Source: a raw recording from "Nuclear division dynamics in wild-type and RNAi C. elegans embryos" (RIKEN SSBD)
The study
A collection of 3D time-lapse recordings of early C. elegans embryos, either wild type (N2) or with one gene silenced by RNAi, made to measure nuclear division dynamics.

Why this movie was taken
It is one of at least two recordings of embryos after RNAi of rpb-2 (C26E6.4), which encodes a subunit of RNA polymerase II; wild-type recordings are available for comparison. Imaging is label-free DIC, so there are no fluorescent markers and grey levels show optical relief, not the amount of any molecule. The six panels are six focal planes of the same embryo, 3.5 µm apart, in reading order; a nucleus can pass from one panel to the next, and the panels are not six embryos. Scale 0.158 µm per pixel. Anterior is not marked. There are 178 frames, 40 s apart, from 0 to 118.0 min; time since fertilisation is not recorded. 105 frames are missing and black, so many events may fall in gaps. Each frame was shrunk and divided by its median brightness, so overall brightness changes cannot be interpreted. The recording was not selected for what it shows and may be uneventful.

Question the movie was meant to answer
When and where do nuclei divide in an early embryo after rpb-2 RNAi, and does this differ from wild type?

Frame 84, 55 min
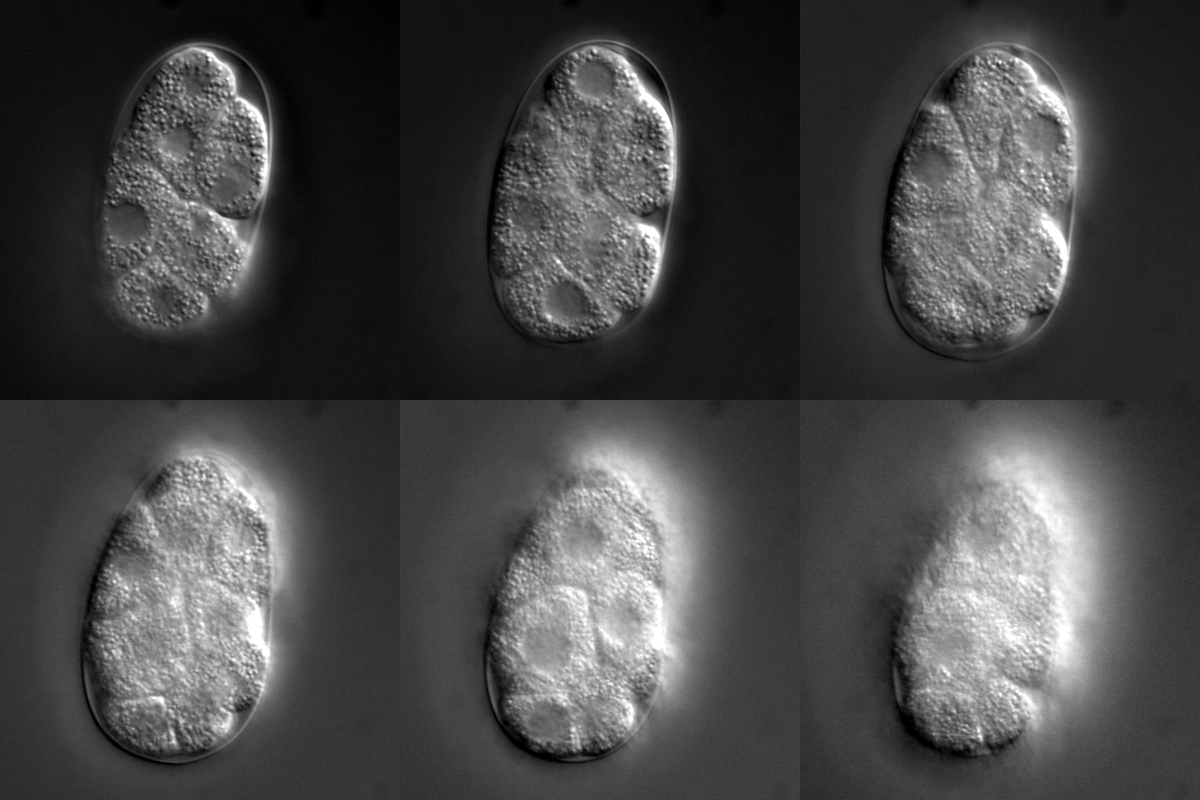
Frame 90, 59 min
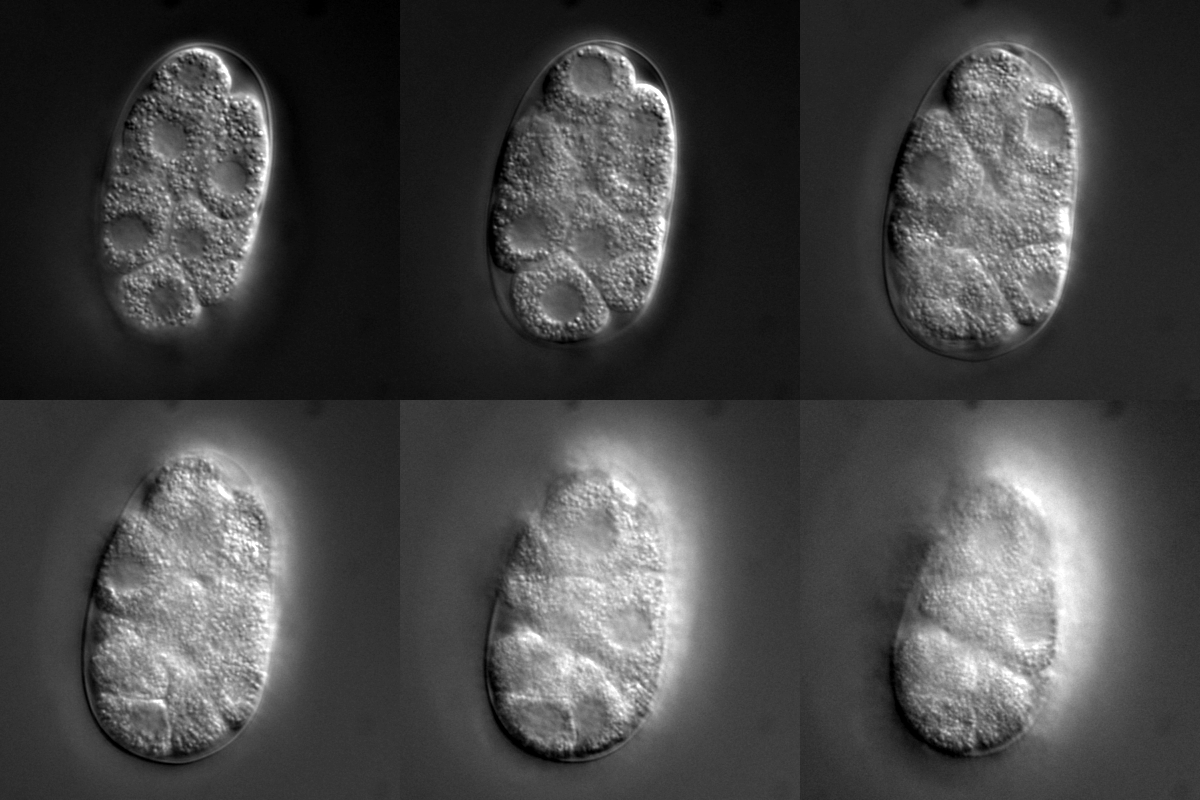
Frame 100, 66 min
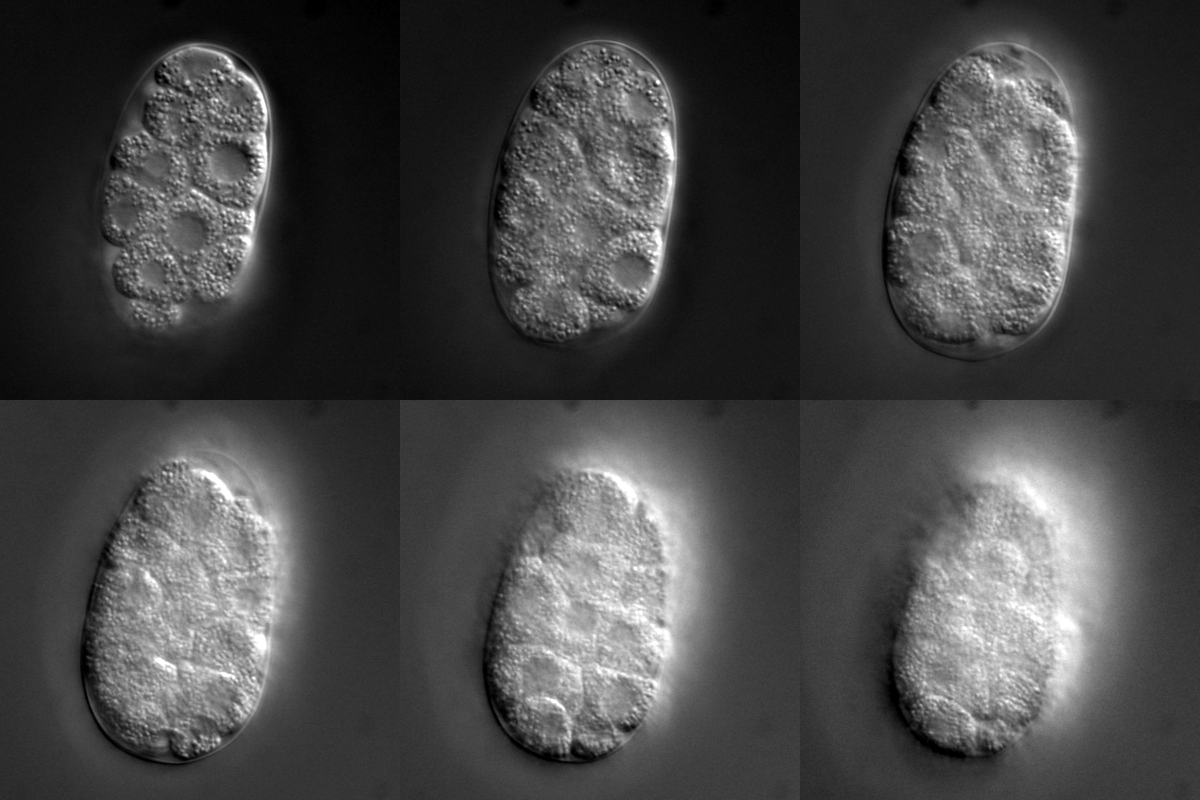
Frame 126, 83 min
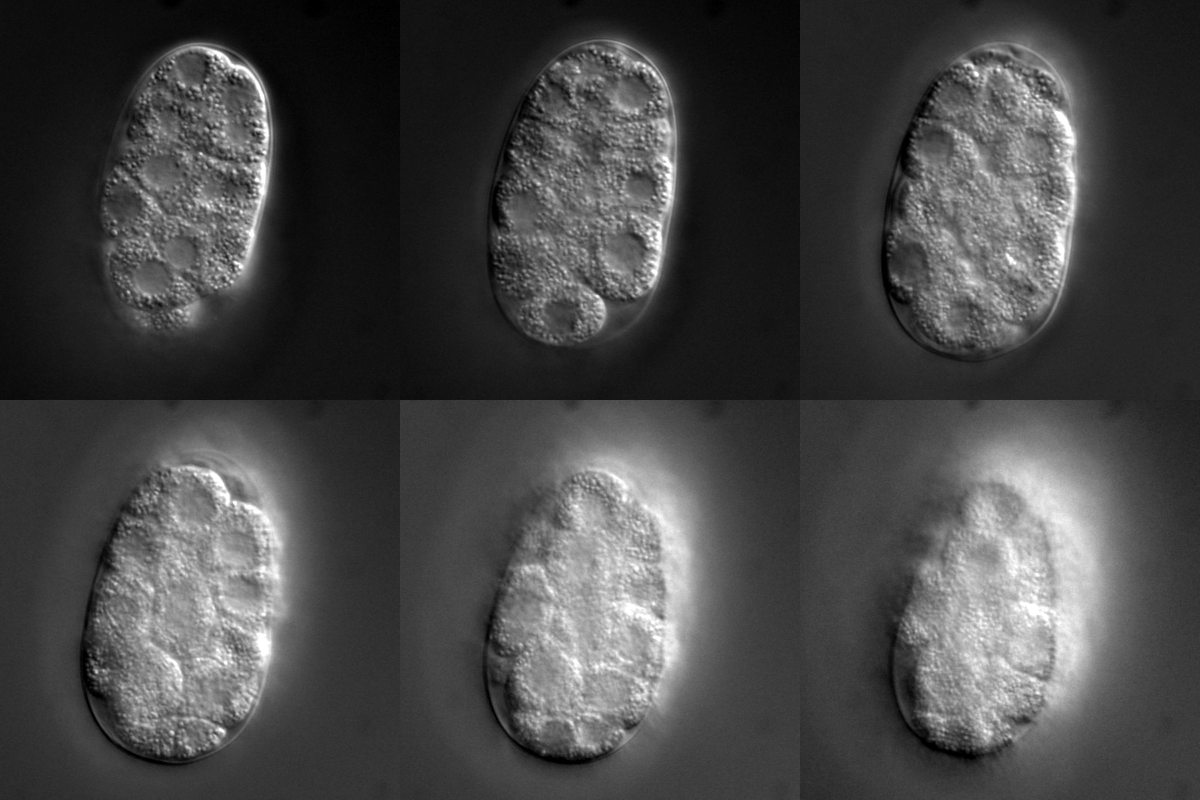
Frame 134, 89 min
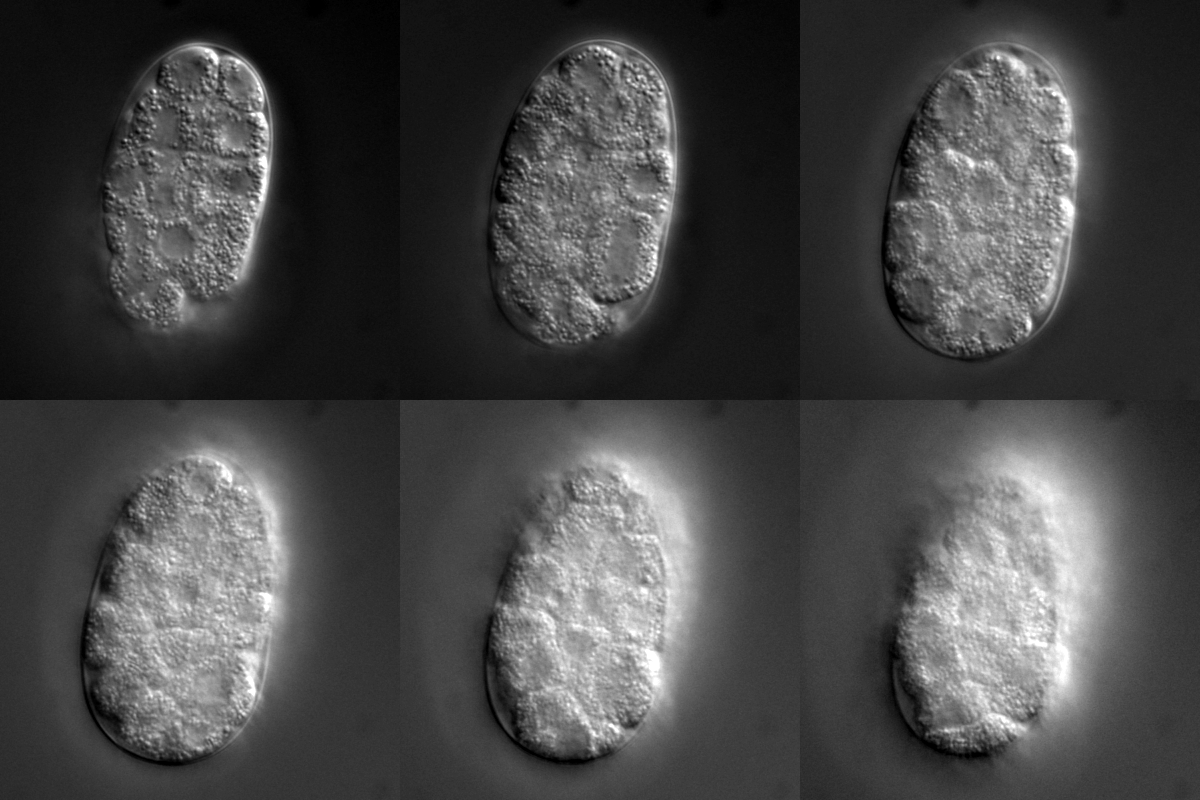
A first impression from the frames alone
Ea fails to sink before it divides early, so early mitosis alone may not explain the gastrulation defect. Seen: the probable Ea nucleus stayed about 5-8 µm below the ventral surface from 66 to 89 min, still in interphase until about 87 min. In the wild-type recording used in the notes it had already sunk to nearly 10 µm by 80-83 min. The lack of inward movement therefore precedes the premature mitosis by several minutes. Inference: the two defects may be parallel outputs of lost transcription, with no need for early division to interrupt ingression. Ingression is known to need embryonic transcription [PMC10081768]; the order of the two defects within one embryo is the informative part.

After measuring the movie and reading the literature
Gut precursor stays shallow before its early division
In two worm embryos with RNA polymerase II knocked down, a gut precursor cell that normally sinks inside at the start of gastrulation lay nearer the surface than in two normal embryos, and in one of the two it was already behind before it divided too early, although whether the early division added to the failure was not tested.

In a normal C. elegans embryo E divides into Ea and Ep, which pause for about 40 min and sink inside before dividing. The first reader said that after rpb-2 RNAi the probable Ea stays shallow before dividing early, so early division may not be the cause.

What speaks against it. The causal test, lengthening the cycle in rpb-2 embryos, cannot be run here. Order can be judged in only 1 of 2 rpb-2 embryos. About half of the depth gap is present soon after E divides. With automatic centres the second rpb-2 cell gains 2.1 µm by 22 min, not far from 2.9 µm in wild type. The main cell moves inward by 1.5-3.5 µm just before mitosis. It lags; it is not frozen.

Seen. I followed E from EMS. In main E divides at about 55.5 min; its near daughter is in interphase until about 85-87 min and divides at 88.7-90 min. In the second rpb-2 embryo the same daughter is elongating by 77 min and split by 81 min, about 24 min after E. In wild type 030210_02 it divides near 94-98 min, about 39 min after E. E divides at 55-57 min in all three, so the clocks agree. At 20 min after E division, depth is 8-9 µm in 2 of 2 wild types and 4-5 µm in 2 of 2 rpb-2 embryos. At 28 min wild type 030210_02 is at 10 µm, with another nucleus outside it, while the main rpb-2 cell is at about 5 µm and in interphase. One wild-type identity is less certain, and two wild types were not lineaged. Optical sections, scaling and missing frames cannot create the gap at 20 min, but plane spacing and centring error are comparable to the rate differences.

Inferred. Lost transcription most likely slows ingression and shortens the cycle separately (about 60%, main embryo). A late start cut short by mitosis is the strongest rival (about 20%). Published wee-1.1 nulls have a 32 min Ea/Ep cycle, like the 33 min here, yet gastrulate, so a cycle of this length alone is not expected to block ingression.

Known already. Gastrulation needs embryonic transcription; gut-less mutants show early E-daughter division with failed gastrulation. What is left as new is a depth trace after rpb-2 RNAi in two embryos, with the lag preceding mitosis in one.

Next test: trace Ea depth and exposed surface in many polymerase II-depleted embryos and wee-1.1 nulls on one clock, and lengthen the rpb-2 E-daughter cycle.

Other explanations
1. Late start, then cut short by early mitosis (both defects contribute). Fits the late inward shift in main and is not excluded; about 20%. Early mitosis as the sole cause: unlikely (about 5%), since main lags while in interphase and a 32 min cycle is compatible with gastrulation in print; not excluded for the replicate (E+24).
2. Different birth position or embryo rotation, not failed movement. Supported by the shallower start and the overlapping automatic rates; against it, the gap to wild type in main grows from about 2.5 to 4.5 µm by E+20 and wild-type Ea becomes covered. Main, replicate and 030210_02 have nearly the same orientation. About 10%.
3. Wrong cell. E was followed from EMS in both rpb-2 movies and in 030210_02; in main its daughter divides well after the MS daughters (about 76 min). About 5%. Which daughter is Ea rather than Ep is less certain.
4. Slower development overall. E divides at 55-57 min in main, replicate and 030210_02, and the rpb-2 daughters divide earlier; rejected.
5. Partial loss of E fate causing both defects is one route for the favoured explanation and cannot be separated here.

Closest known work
Nearest opened: PMC4152275 (Robertson 2014). Same: gut-less mutants have early-dividing E daughters that do not initiate gastrulation; wee-1.1 nulls shorten the 2E cycle from 42 to 32 min and gastrulate, and the paper concludes that E cell-cycle control 'is not essential for gastrulation'. Differs: a mutant, no depth trace, no polymerase knockdown.
PMC10081768 (opened): says C. elegans gastrulation relies on embryonic transcription, citing Powell-Coffman, Knight and Wood 1996 ('Onset of C. elegans gastrulation is blocked by inhibition of embryonic transcription with an RNA polymerase antisense RNA'). That paper could not be opened; that it also reports early Ea/Ep division is from memory, a lead only.
PMC4991786 (opened): ama-1 RNAi gives 92.5% gastrulation-defective embryos, scored by P4 position in fixed embryos.
PMC3583717 (opened): Ea/Ep internalise by apical contraction and covering; a surface cell that contracts before dividing loses its covering, which supports the interruption rival.
Left as new: a timed depth trace of the E daughter after rpb-2 RNAi (2 embryos), with the lag before mitosis in 1.

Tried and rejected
Taking the anterior midline nucleus in plane 1 as Ea: rejected, it descends from MS. In-plane edge distance alone: kept only as a check, since ventral is oblique to the planes; a 3D ellipsoid distance was used. Automatic centres differ from hand centres by up to about 2 µm (once about 3), so both are reported. My earlier wording that both rpb-2 embryos were equally shallow is withdrawn: fitted depths at E+20 are 3.9-4.0 and 4.8-5.2 µm. Closer views of 030304_01 and of the main sister cell were not shown because the picture limit was reached; the sister's division time in main was not determined.

